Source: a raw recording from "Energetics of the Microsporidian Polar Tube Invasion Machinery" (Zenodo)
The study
The authors film live spores of the microsporidian Anncaliia algerae in a polar tube firing (germination) assay, in media containing 0, 0.5, 1, 2, 3 or 4% methylcellulose, a thickener that raises the viscosity of the medium.

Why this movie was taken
It is one recording of many, Spore 6 of the 0.5% condition; the collection allows spores to be compared across viscosities, with 0% as the control. There is a single panel and one greyscale channel of high-speed transmitted light (exact contrast method uncertain). There is no fluorescent marker: brightness reflects refraction and focus. Field 44.7 by 29.9 µm, 0.1524 µm per pixel; 361 frames, 7.59 ms apart (about 132 per second), 0 to 2.73 s. Time 0 is only the start of the clip; the germination trigger, its timing and the temperature are unknown. The authors cropped the clip in space and time around one spore, but other spores and their tubes may be in view, and the record does not say which spore is number 6. All frames are kept, with light smoothing and a fixed nonlinear contrast curve that boosts faint detail near the background grey.

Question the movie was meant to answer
How does a spore's polar tube behave over time in 0.5% methylcellulose, including whether, when, how fast and how far any tube extends?

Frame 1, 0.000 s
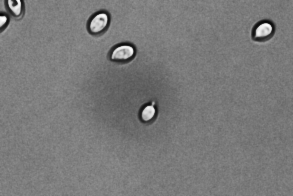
Anncaliia algerae spores are dormant, thick-walled infectious cells, each carrying a spring-loaded injection device. From other work, the polar tube lies coiled inside the spore, fixed to an anchoring disc beneath the thin apical wall, with the membranous polaroplast in front and the posterior vacuole behind. On germination, osmotic pressure is thought to build, the apex ruptures and the tube everts like a turned-out sleeve, often reaching many times the spore's length in about a second or less. The sporoplasm, nuclei included, then squeezes through it into a host. Methylcellulose loads this machine with extra drag, so tube speed and length in 0.5%, compared with 0%, test how the energy is spent.

Most spores here look intact: plump, refractile ovoids roughly 4 µm long, some tapering to one end, with no tube outside. The spore near the middle of the field differs. It is slightly smaller in outline, and a short, bright nub, well under 1 µm, pierces the dark rim at its narrow end. This is probably the apex, either just opening to release the tube or simply bearing a pre-existing protrusion; one frame cannot distinguish them. The diffuse shadow around it is probably something out of focus, not discharged contents.

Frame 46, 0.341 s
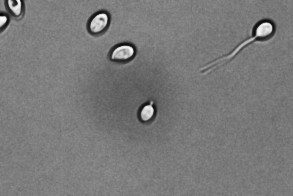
The spore at the far right of the field has germinated, so this is the first unambiguous firing event. Its apex was closed through 0.114 s, and a stub about 1.5 µm long protruded from the pointed end by 0.167 s. The tube reached roughly 2.5 µm by 0.227 s, 5.5 µm by 0.288 s and 10 µm now, so it sped up from about 20 to 80 µm/s despite its growing length. Pressure probably drives eversion, with new tube turning out at the advancing tip; the slow start may reflect the apex yielding before the tube runs freely. The pale lines that separate distally probably arise from tube tilted out of focus, rather than a second tube.

The spore body keeps its refractile filling and outline, so there is no sign yet that the sporoplasm has left. The middle spore's nub has not lengthened, making active firing there unlikely; it is probably pre-existing. The other spores remain ungerminated.

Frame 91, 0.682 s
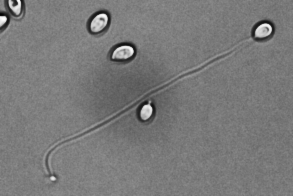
The germinated spore passes its peak speed of eversion and slows, but its tube may still be growing. The tube measured about 15 µm at 0.394 s, 25 µm at 0.455 s and 35 µm at 0.516 s, peaking near 150–180 µm/s. It then slowed to roughly 50–65 µm/s and reached about 40 µm, about ten spore lengths, at 0.622 s. After that the outermost 3 µm or so swings out of the focal plane, so the apparent standstill is only a lower limit on length. Slowing could mean that the coiled store is running out, that pressure is falling or that drag is rising; the frames cannot separate these.

The distal end kinks as it slows, and the kink opens into a hook while the shaft stays fairly straight, so the tube is flexible and may be buckling near its tip. The bright dot starts at the kink, with paler tube still running beyond it, so it is probably tube turning end-on rather than emerging cargo.

Inside the spore a dark crescent appears around 0.43–0.455 s and rounds up, and the interior dims by about 8% while unfired spores change about 2%. This is therefore a real change in the fired spore, probably the posterior vacuole expanding as the coil leaves, though the spore remains refractile.

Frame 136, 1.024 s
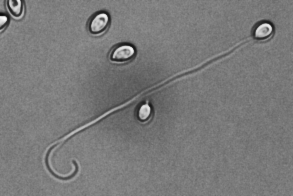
The germinated spore continues to evert tube, now at a rapidly falling rate. The hidden distal end swings down into view and the bright dot vanishes, showing a curl that makes the visible tube about 43 µm at 0.743 s. The free end then winds inward, to about 44 µm by 0.849 s and nearly 45 µm now, about eleven spore lengths. That is roughly 9 µm/s falling to about 4 µm/s, a small fraction of the peak. The first part of the gain is partly already everted tube coming into view; the later gain, at the free end of an otherwise steady curl, is better explained by slow eversion at the tip.

The rest of the curl and the shaft keep their paths, as expected if the driving push is weak and viscous drag and tube stiffness resist further bending. No sporoplasm droplet appears at the tip, and the spore still looks refractile, so cargo transfer is undemonstrated. The distal shaft brightens at about 0.75 s, just as the curl flattens into view and before any change in the other spores; the tube has probably changed height, which is likelier than passing contents. The middle spore pivots slightly without lengthening its nub, and the others remain unfired.

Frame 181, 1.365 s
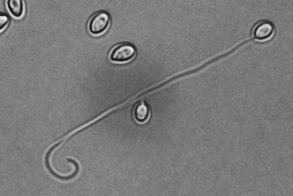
The germinated spore is still lengthening its tube, though only at a creep. The free end of the curl winds inward by about 0.8 µm, bringing the visible tube to roughly 45.5 µm, while the outer bend and shaft stay put. That averages a little over 2 µm/s, a tiny fraction of the peak. New length appearing only at the end, beyond a stationary tube, fits eversion at the tip, perhaps driven by the last of the pressure or slowed by the final coil turns. A tilted tip coming into view remains possible, especially as focus is drifting.

That drift alters the rims and interiors of unfired spores too, so the fired spore's further change of look is not evidence of emptying, and no sporoplasm appears at the tip. The middle spore turns and shifts about 0.5 µm beside the tube without lengthening its nub, probably by Brownian motion or local flow. No other spore fires.

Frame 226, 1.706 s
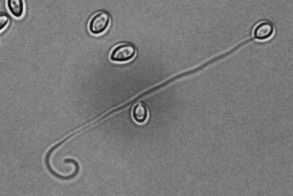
The germinated spore's tube has all but stopped. Its free end appears to creep inward by only another 0.4–0.5 µm, little more than 1 µm/s and about half the previous rate, while the outer bend and the shaft's path hold still. This fits the last of the eversion dying away, with the pressure nearly spent or the coiled store almost used up. The gain is close to what the drifting focus could produce by sharpening a tilted tip, so continued growth is only probable.

The distal shaft gradually turns from bright to dark-cored, working along the tube without any discrete bulge moving. The unfired spores' interiors dim as well, so focus drift explains this better than sporoplasm passing through. The fired spore keeps its outline and no droplet forms at the tip, leaving cargo transfer undemonstrated.

The middle spore drifts about 0.3 µm and its nub looks less prominent, probably through tilt or focus, which again argues against firing. No other spore germinates.

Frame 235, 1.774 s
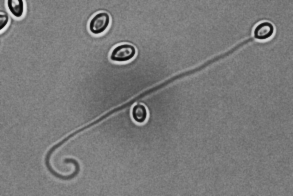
The germinated spore's tube holds its length and shape, with the curl's free end, outer bend and shaft all in place. Over these 68 ms, the earlier creep of about 1 µm/s would add less than 0.1 µm, under one pixel, so the frames cannot tell a fully stopped tube from one still everting very slowly.

All the spores, fired and unfired, gain thicker dark rims and darker interiors together, so this is a focus shift rather than the fired spore emptying. The last pale stretch of the distal shaft also turns dark-cored, with no travelling bulge. That strengthens the case against reading the shaft's contrast as passing sporoplasm, and no droplet appears at the tip.

The middle spore's dark rim now looks nearly closed where the nub crossed it. Its apparent breach therefore depends at least partly on focus or tilt, which weakens the idea of an opened apex. No other spore fires.

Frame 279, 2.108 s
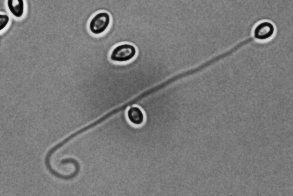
The germinated spore's tube is still lengthening very slowly. Its free end winds inward by another 0.5–0.6 µm, while the shaft and outer bend keep their paths. That averages just under 2 µm/s, no slower than the creep measured up to 1.706 s, so my earlier picture of eversion steadily dying away is not supported. Growth confined to the end still fits slow eversion at the tip under weak residual pressure, although a tilted tip settling into focus could also add visible length.

The fired spore's interior becomes smoother and paler while the nearest unfired spores keep their internal spots. Loss of contents or an expanding posterior vacuole is possible, but the spore keeps its outline, focus is unsteady and no sporoplasm appears at the tip.

The middle spore turns about 20° and shifts about 0.7 µm, probably by Brownian motion or local flow. Its narrow end stays beside the tube without visibly bending it or firing. No other spore germinates.

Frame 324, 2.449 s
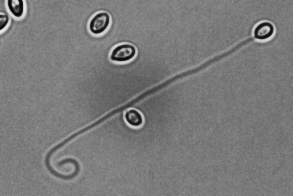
The germinated spore keeps adding tube at a creep. The free end winds inward by roughly another 0.5 µm along the same curve, about 1.5 µm/s, bringing the visible tube to about 47 µm. The shaft and outer bend hold their paths, so the new length still appears only at the end. Such a sustained slow rate probably means weak residual pressure is everting the last of the tube, although a tilted tip coming into focus could contribute. The curl's steady turn may reflect built-in curvature or contact with a surface.

Faint internal spots reappear in the fired spore as rims thin and interiors brighten across unfired spores too. This focus change weakens my suggestion at 2.108 s that its smooth interior meant lost contents or an expanded vacuole. No sporoplasm appears at the tip.

The middle spore turns a little further and shifts about 0.4 µm, probably passively. No other spore fires.

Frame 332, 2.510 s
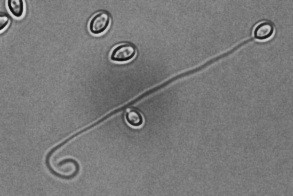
The germinated spore's tube shows no resolvable change: the shaft, outer bend and inner free end of the curl all keep their places. At the recent creep of about 2 µm/s, this 61 ms would add only about 0.12 µm, less than one pixel, so slow eversion could be continuing or could have stopped.

The middle spore's bright nub returns at its narrow end over the first 20–30 ms, crossing the dark rim next to the tube, but it does not then lengthen. Rims thin and interiors brighten in every spore at the same time, so the focus shift is probably revealing a fixed apical feature rather than an apex rupturing. A firing tube would be expected to keep growing, as the germinated spore's stub did.

The fired spore's interior pales along with those of unfired spores, so this is not evidence of emptying. No sporoplasm appears at the tube tip, and no other spore fires.

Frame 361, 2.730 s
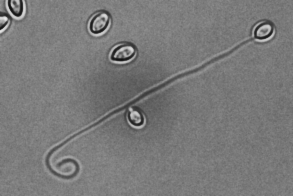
The germinated spore's tube is now nearly static. The shaft and outer bend hold their paths, and the curl's free end gains at most 0.2 µm or so in 220 ms, under 1 µm/s, so eversion has probably slowed again or stopped, with the visible tube near 47 µm.

The tube probably still holds its cargo. In A. algerae the sporoplasm normally leaves after a static phase, and the whole sequence takes about 1.6 s [PMC10381864]. In two sister recordings at 0.5% and one at 0%, a droplet appears at the tip 1.1–1.3 s after the tube emerges; the 0% tube then fades to about a third of its contrast, and the tubes shorten. Here about 2.6 s have passed with no droplet, no shortening and no loss of tube contrast compared with the same focus at 1.706 s along the proximal shaft. Delivery is therefore late or blocked, and the movie does not show which.

The middle spore turns back by roughly 10° and shifts about 0.3 µm, probably passively. Its nub moves with the body and stays the same length throughout, which further supports a fixed apical feature over a firing tube. The other spores remain ungerminated, so this interval ends with only one spore having fired.

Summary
A microsporidian spore infects by everting a coiled polar tube through its apex, probably under osmotic pressure, to make a conduit for its sporoplasm. Here one Anncaliia algerae spore, at the far right, fires. Its apex is closed through 0.114 s and bears a stub of just over 1 µm by 0.167 s. The tube accelerates to about 10 µm at 0.341 s, peaks near 150–180 µm/s and reaches roughly 35 µm by 0.516 s. It then slows progressively, to about 40 µm around 0.62 s, 43 µm by 0.74 s and 44 µm by 0.85 s, while its distal end kinks, tips out of focus and settles as a curl. The free end creeps on to about 47 µm by 2.449 s, then barely changes through 2.730 s. Declining pressure, an exhausted coil and rising drag could each explain the slowing. From about 0.43 s a dark crescent forms inside the fired spore and its interior dims, before any focus drift, probably as the posterior vacuole expands. No sporoplasm appears at the tip. No other spore fires, and the middle spore's apical nub never lengthens.

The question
The movie answers partly. For this spore, whether and when are clear: the tube emerges between 0.114 and 0.167 s. How fast is clear in outline: slow start, peak near 150–180 µm/s, then slowing to about 4 µm/s by 1 s and 1–2 µm/s later. How far is about 47 µm, roughly eleven to twelve spore lengths. That is a projected length, so tilt could hide some. A sister spore at 0.5% reached about 61 µm, so this tube need not be fully everted. Whether growth has stopped is unresolved. One firing in 0.5% methylcellulose cannot show a viscosity effect, and cargo delivery is not seen.

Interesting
First, cargo delivery is late or blocked. In two sister recordings at 0.5% and one at 0%, a droplet leaves the tip 1.1–1.3 s after the tube emerges; the 0% tube then fades sharply, and the tubes shorten. Here 2.6 s pass with no droplet, and the proximal shaft keeps its contrast at matched focus, so it is probably still loaded. Another 0.5% spore also shows no droplet in about 1.4 s. Longer recording with a nuclear label would show whether the cargo is stuck or just slow.

Second, the tube gains about 2.3 µm at its free end between 1.024 and 2.449 s, while the shaft stays still. About 1.2 µm of growth remains when frames of similar focus are compared, from 1.706 s to the end, so focus alone does not explain it. A sister tube also creeps before its cargo emerges. Residual pressure everting the last tube is likely; a surface label fixed to the shaft would separate it from tilt.

Third, the free end spirals inward while the proximal shaft stays nearly straight. The distal tube may retain curvature from its coiled packing, or slow eversion may allow bending or surface contact to steer it. The shape is clear, the cause a guess. Comparing curl radius with coil radius by electron microscopy, and firing spores away from glass, would test this.

Fourth, the smaller middle spore carries a fixed apical nub that turns with it. It could be an aborted firing, a damaged apex or a wall feature; I am fairly sure only that it is not firing. Tube-protein immunolabelling and electron microscopy would help.

